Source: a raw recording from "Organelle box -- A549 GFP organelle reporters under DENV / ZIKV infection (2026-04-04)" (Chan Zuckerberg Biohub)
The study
Live A549 human lung adenocarcinoma cells, each well carrying one GFP-tagged organelle marker, were imaged in 3D every 6 h on a spinning-disk confocal, either uninfected or infected with Dengue or Zika virus. The collection allows organelles to be compared across the three conditions. For this marker there is one well per condition and nine fields per well; fields of one well may overlap and are not independent replicates.

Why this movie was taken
It is one Dengue field (well D2) of the EDC4 line, not chosen for what it shows. Left: GFP-tagged EDC4, a P-body marker, as a maximum projection that may not span the full cell depth, reduced in size, gamma 0.7, fixed contrast; the brightest parts can saturate. Right: label-free phase, one plane, reconstructed from brightfield. Five frames at 0, 6, 12, 18 and 24 h after the first; filming began a few hours after virus was added, dose not given. Scale 0.352 µm per pixel. No channel reports which cells are infected. Bleaching, drift and focus are uncorrected, and cells can move, divide or detach unseen between frames.

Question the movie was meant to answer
Do the EDC4-GFP signal and the cells' appearance change over 24 h in the Dengue-infected well, and if so, how?

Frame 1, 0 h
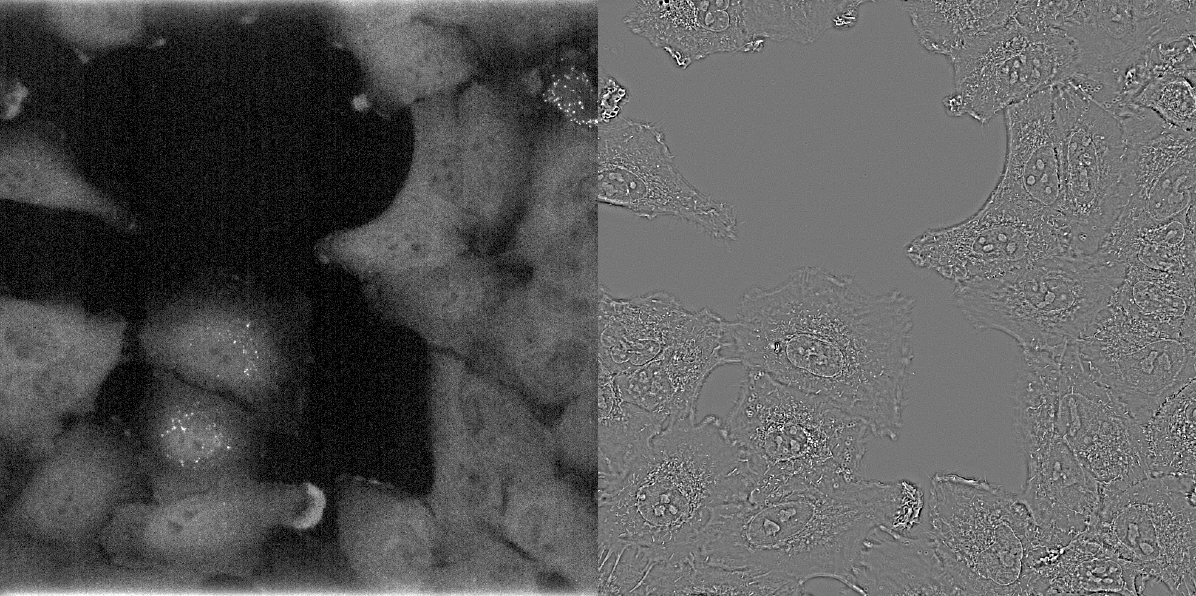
A549 cells are spread in a patchy epithelial sheet, and the experiment asks whether Dengue infection alters their mRNA-decay machinery. EDC4 is a scaffold that brings the decapping enzyme DCP2 together with its activator DCP1A. It concentrates with translationally silent mRNA in P-bodies, cytoplasmic condensates that exchange molecules with a dilute pool. Dengue RNA replicates on remodelled ER membranes. In other work Dengue inhibited P-bodies, West Nile virus diverted P-body proteins to replication sites and yellow fever virus made them accumulate [PMC6513825], so loss of puncta is one possible outcome, not the only one.

At this first time point, already hours after virus was added, only three cells carry obvious puncta: two neighbours beside the gap, with about 20 and 28 each near the nucleus, and a compact cell within the sheet, cut by the edge of the view, with about 40. These are probably P-bodies, although autofluorescent lysosomes could look similar. Most other cells show only a diffuse haze that extends over the nucleus and is weaker in nucleoli; it may combine dispersed EDC4-GFP with autofluorescence. Uneven tagging, P-body assembly or focal coverage could explain this difference, so it cannot be assigned to infection.

Most cells look healthy, flat and adherent, with distinct nucleoli and thin lamellae reaching into open space. A few granular, retracted bodies, one with a bright crescent, may be stressed or dying cells.

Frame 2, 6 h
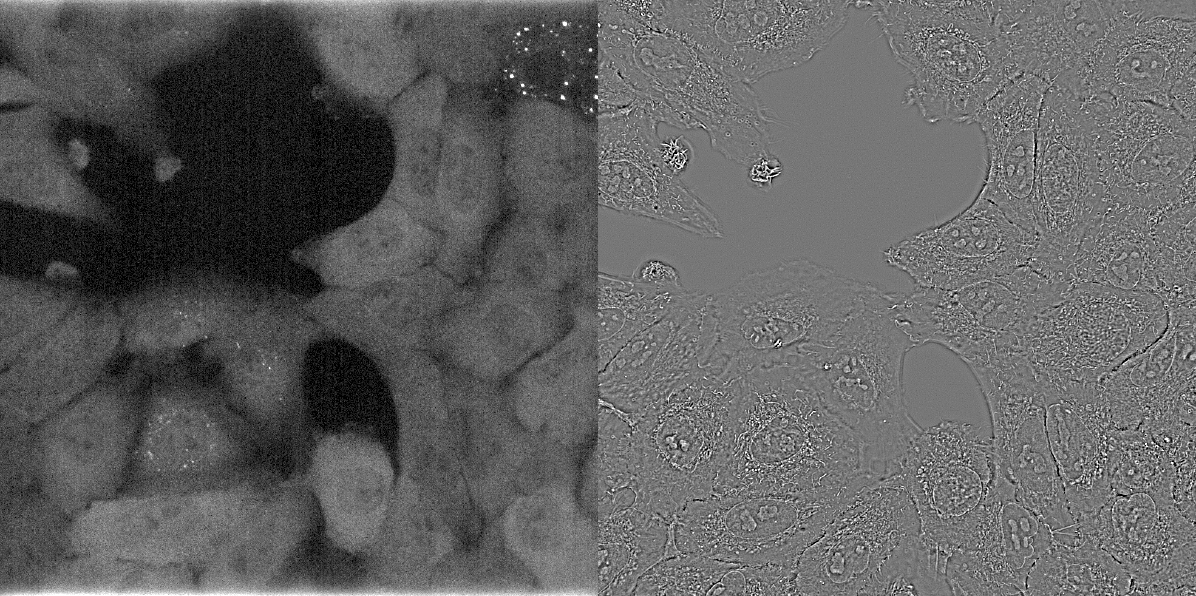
The sheet is still healthy and closing its gaps: lamellae from cells on both sides have met and joined, leaving a small enclosed hole in what was open space. Bare area falls from about 28% to 15% of the view. P-body signal changes differently from cell to cell.

Where one large punctate cell lay beside the gap, two nuclei now sit 34 µm apart, one on each side of the old nucleus's place, so that cell has very probably divided, though migration is not excluded. The two cells carry about ten and seven puncta, mostly dimmer, against about 20 in the mother. In other work P-bodies dissolve around mitosis and re-form as it ends, and daughters start with fewer than the mother had [PMC3534667], so this decline need not be viral. Their neighbour below keeps a similar number of puncta, dimmer and more widely spread around the nucleus, perhaps through flattening or focus.

At the edge of the view, a punctate cell, probably the compact one seen earlier, is now spread, with large, bright P-bodies over a weak haze about half that of its neighbour. Haze therefore does not track P-body content; cell thickness and autofluorescence probably contribute. Nothing here shows a field-wide P-body loss or widespread cell death.

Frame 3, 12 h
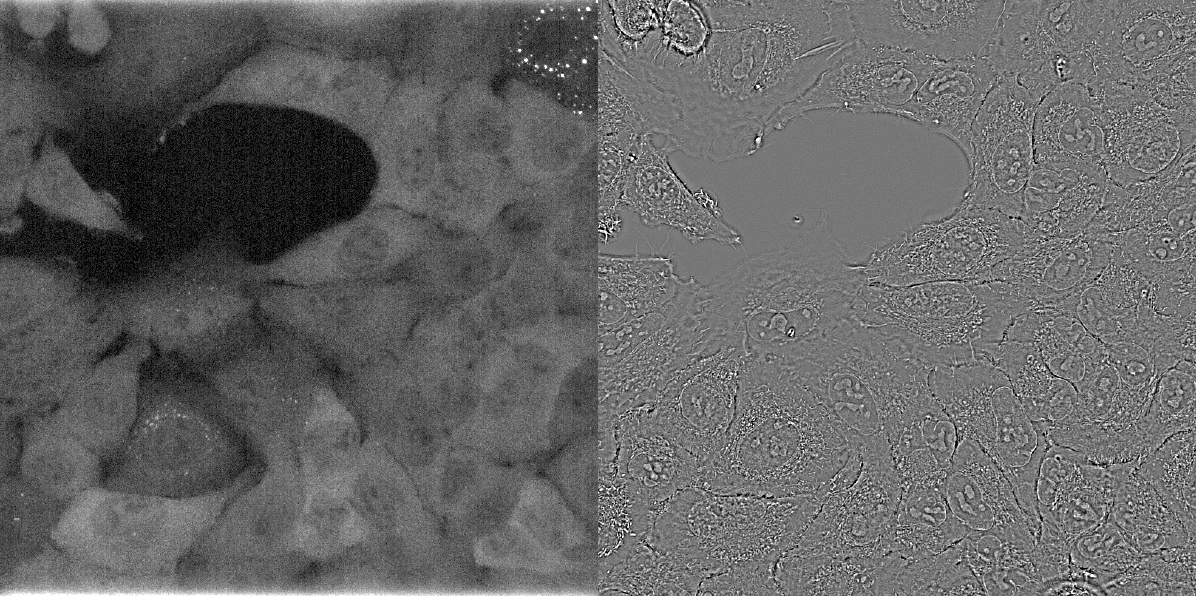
The sheet keeps closing its gaps: the small enclosed hole is now covered by cells, and cells have moved in along the far side of the larger opening, leaving a smooth, rounded margin; bare area is down to about 9% of the view. Spreading and migration probably drive this, with division adding cells. More small, closely packed cells now lie around the former hole. Two adjoining rounded cells of similar size at the sheet's corner, still tethered by retraction fibres, are probably a pair finishing division, though rounding before death looks similar.

P-bodies still vary by cell. The cell at the edge of the view keeps large, bright puncta around its nucleus, and the central punctate cell keeps a similar number of small ones, about 22, now mostly arced along one side of its nucleus over a dimmer haze, which fits flattening. The probable sister cells have not regained the mother's puncta: each shows only about seven, fainter than before. P-bodies normally re-form soon after mitosis, so division alone explains this less well; dilution, focus, bleaching or infection remain possible. Most cells still adhere with intact nucleoli, showing no widespread cytopathic effect.

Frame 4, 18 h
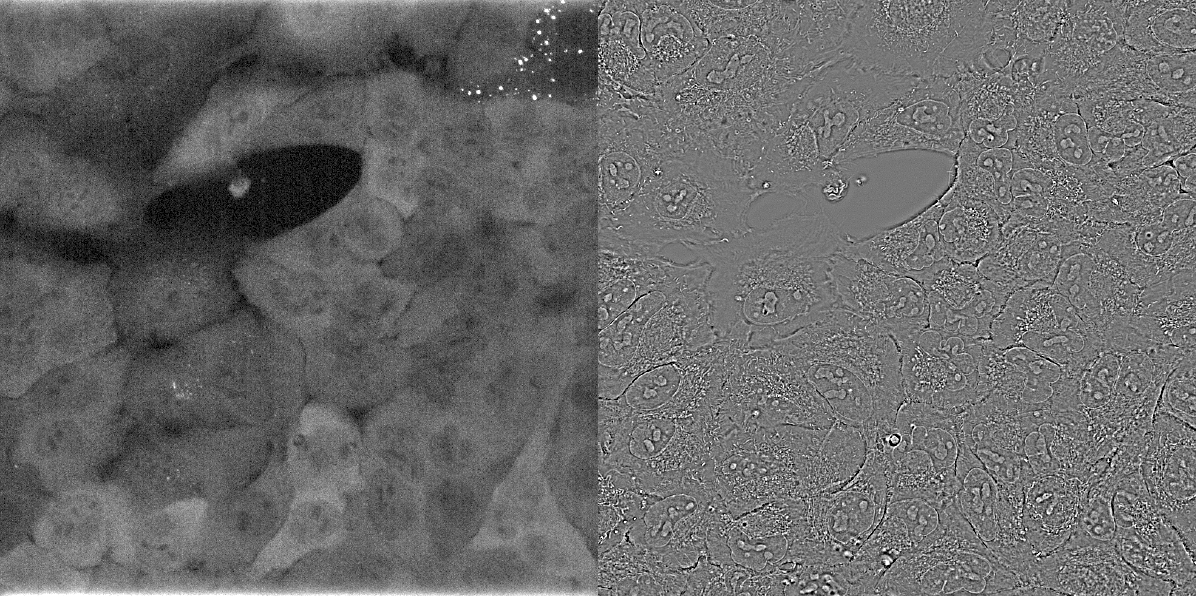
The central punctate cell has very probably divided. At 12 h it had one nucleus; now two lie about 22 µm apart on either side of its former centre, with a new cell border between them. P-bodies normally dissolve around mitosis and re-form in the daughters without memory of the mother's number [PMC3534667], so the unequal signal is notable: one daughter has a compact, bright cluster beside its nucleus and the other only about four spots. Unequal re-formation could explain this; so could puncta that are lysosomes, which persist through division, or focus.

The sheet keeps sealing its opening, now a narrow lens bridged at one end by thin lamellae and about 2% of the view. The wedge-shaped cell on its left has flattened into this space. The two rounded corner cells are gone, and flat neighbours with intact nuclei lie there, which favours completed division over death, though replacement is possible. Closely paired nuclei by the opening's far margin suggest more division. A small granular body at the gap edge is probably debris or a dying cell's remnant, but the sheet shows no widespread cytopathic effect.

At the edge of the view, bright puncta now surround two adjoining nuclei separated by a border; the earlier cell divided or a similar neighbour came into view. The first presumed sisters have faded almost to the level of puncta-free cells, for reasons that cannot be assigned to Dengue.

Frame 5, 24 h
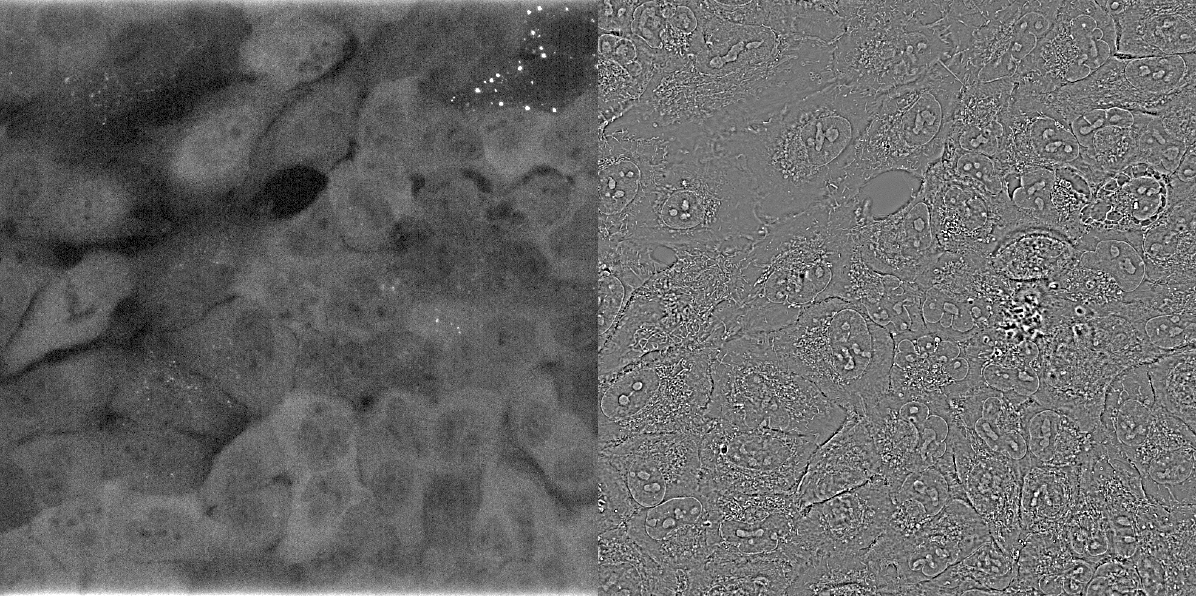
The epithelial sheet has almost sealed its opening: cells along the left side have spread their lamellae across it, leaving a small oval hole and a smaller slit, together under 1% of the view. Cells are still dividing. An elongated cell near the sheet's left side has no nuclear outline and holds a dark, bent band of condensed chromosomes that excludes the haze, so it is in mitosis before anaphase. No P-bodies stand out in it, as expected at this stage, though most neighbours also lack them.

The granular body at the gap edge is gone, probably detached or displaced. New, local stress may appear deeper in the sheet, where coarse granules lie among the crowded cells, and a nearby cell has a beaded outline with gaps around it but still an intact nucleus with nucleoli. The granules could be a cell breaking up or debris on top; crowding or infection could contribute, but most neighbours keep intact nuclei.

The two adjoining cells at the edge of the view retain large, bright P-bodies. In the central daughter that held the compact cluster, about 19 smaller, fainter puncta now lie around the nucleus, suggesting dispersal or partial disassembly, though focus could contribute; the other daughter still has only a few. Faint spots now show in an upper-left cell and near the granules, where autofluorescence is plausible. Over 24 h, EDC4 therefore changed cell by cell, without a field-wide loss of P-bodies attributable to Dengue.

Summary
EDC4 scaffolds mRNA-decapping proteins and concentrates in P-bodies, condensates that can grow, dissolve at mitosis and re-form in daughter cells. At 0 h, A549 cells form a patchy sheet, and only three cells have obvious puncta, presumed to be P-bodies. By 6 h one of these has very probably divided: two cells lie on either side of its former place, with about ten and seven puncta against some 20 before. These fade almost to background by 18 h.

The other central punctate cell has dimmer puncta spread around its nucleus at 6 h and arced beside it at 12 h. By 18 h it too has very probably divided, unequally in signal: one daughter holds a compact cluster, which becomes many fainter spots at 24 h, and the other has only a few. At the edge of the view, puncta are larger and brighter from 6 h and persist to 24 h, around two adjoining nuclei by 18 h.

Meanwhile lamellae spread, visible nuclei rise from about 25 to over 50, and bare area falls from about 28% of the view to under 1%. Divisions continue, with one cell caught in mitosis at 24 h. Most cells still have intact nuclei and nucleoli.

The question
The movie partly answers the question. EDC4-GFP does change, but differently in each cell: puncta drop and then fade in the first presumed sisters (0 to 18 h), become unequal between the central daughters (18 h) and finer in one (24 h), and persist at the edge of the view (6 to 24 h). Bright puncta show no field-wide loss or gain, and the haze within cells varies by less than a fifth, but so few cells have puncta that a modest effect could be missed.

The cells' appearance changes mainly through spreading, division and crowding, with possible local stress at 24 h and no widespread cytopathic effect. Three companion uninfected fields also go from patchy to nearly confluent. Two of them contain weak-haze cells with bright, lasting puncta, and in the third, faintly punctate cells lose most of their spots over 24 h. Neither change therefore needs Dengue to explain it. This is one well per condition, infected cells are unmarked, and focus, bleaching and cell replacement remain uncontrolled, so a Dengue effect is neither shown nor excluded.

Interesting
1. Puncta stand out in a few cells, and the cells at the edge of the view combine bright puncta with haze about half that of their neighbours or less. The same combination occurs in uninfected fields, so it is probably a property of the line. Tagging may be mosaic, with haze mainly autofluorescence, or condensation may deplete the dilute EDC4 pool. Untagged A549 controls, EDC4 antibody staining and photobleaching recovery could separate these.

2. Puncta differ after presumed divisions: the first sisters fade, and the central daughters are unequal at 18 and 24 h. In other work P-bodies re-form promptly after mitosis [PMC3534667], and in an uninfected field a bright-punctate cell with one nucleus at 18 h appears as two cells at 24 h, both rich in puncta. Dilution, unequal re-formation, focus, infection or inherited lysosomes could explain the difference. Confidence is moderate for division, which was not seen directly, and low for the cause. Imaging every few minutes with a nuclear marker, followed by staining for DDX6, LAMP1 and Dengue NS3 or dsRNA, would test it.

3. At 24 h coarse granules and faint EDC4-channel spots appear close together, near a cell with a beaded outline but an intact nucleus. This could be local death, stress or overlying debris with autofluorescence. The granules are clear, but a link to the spots is speculative. Caspase and membrane-integrity dyes, viral staining and spectral imaging would help.

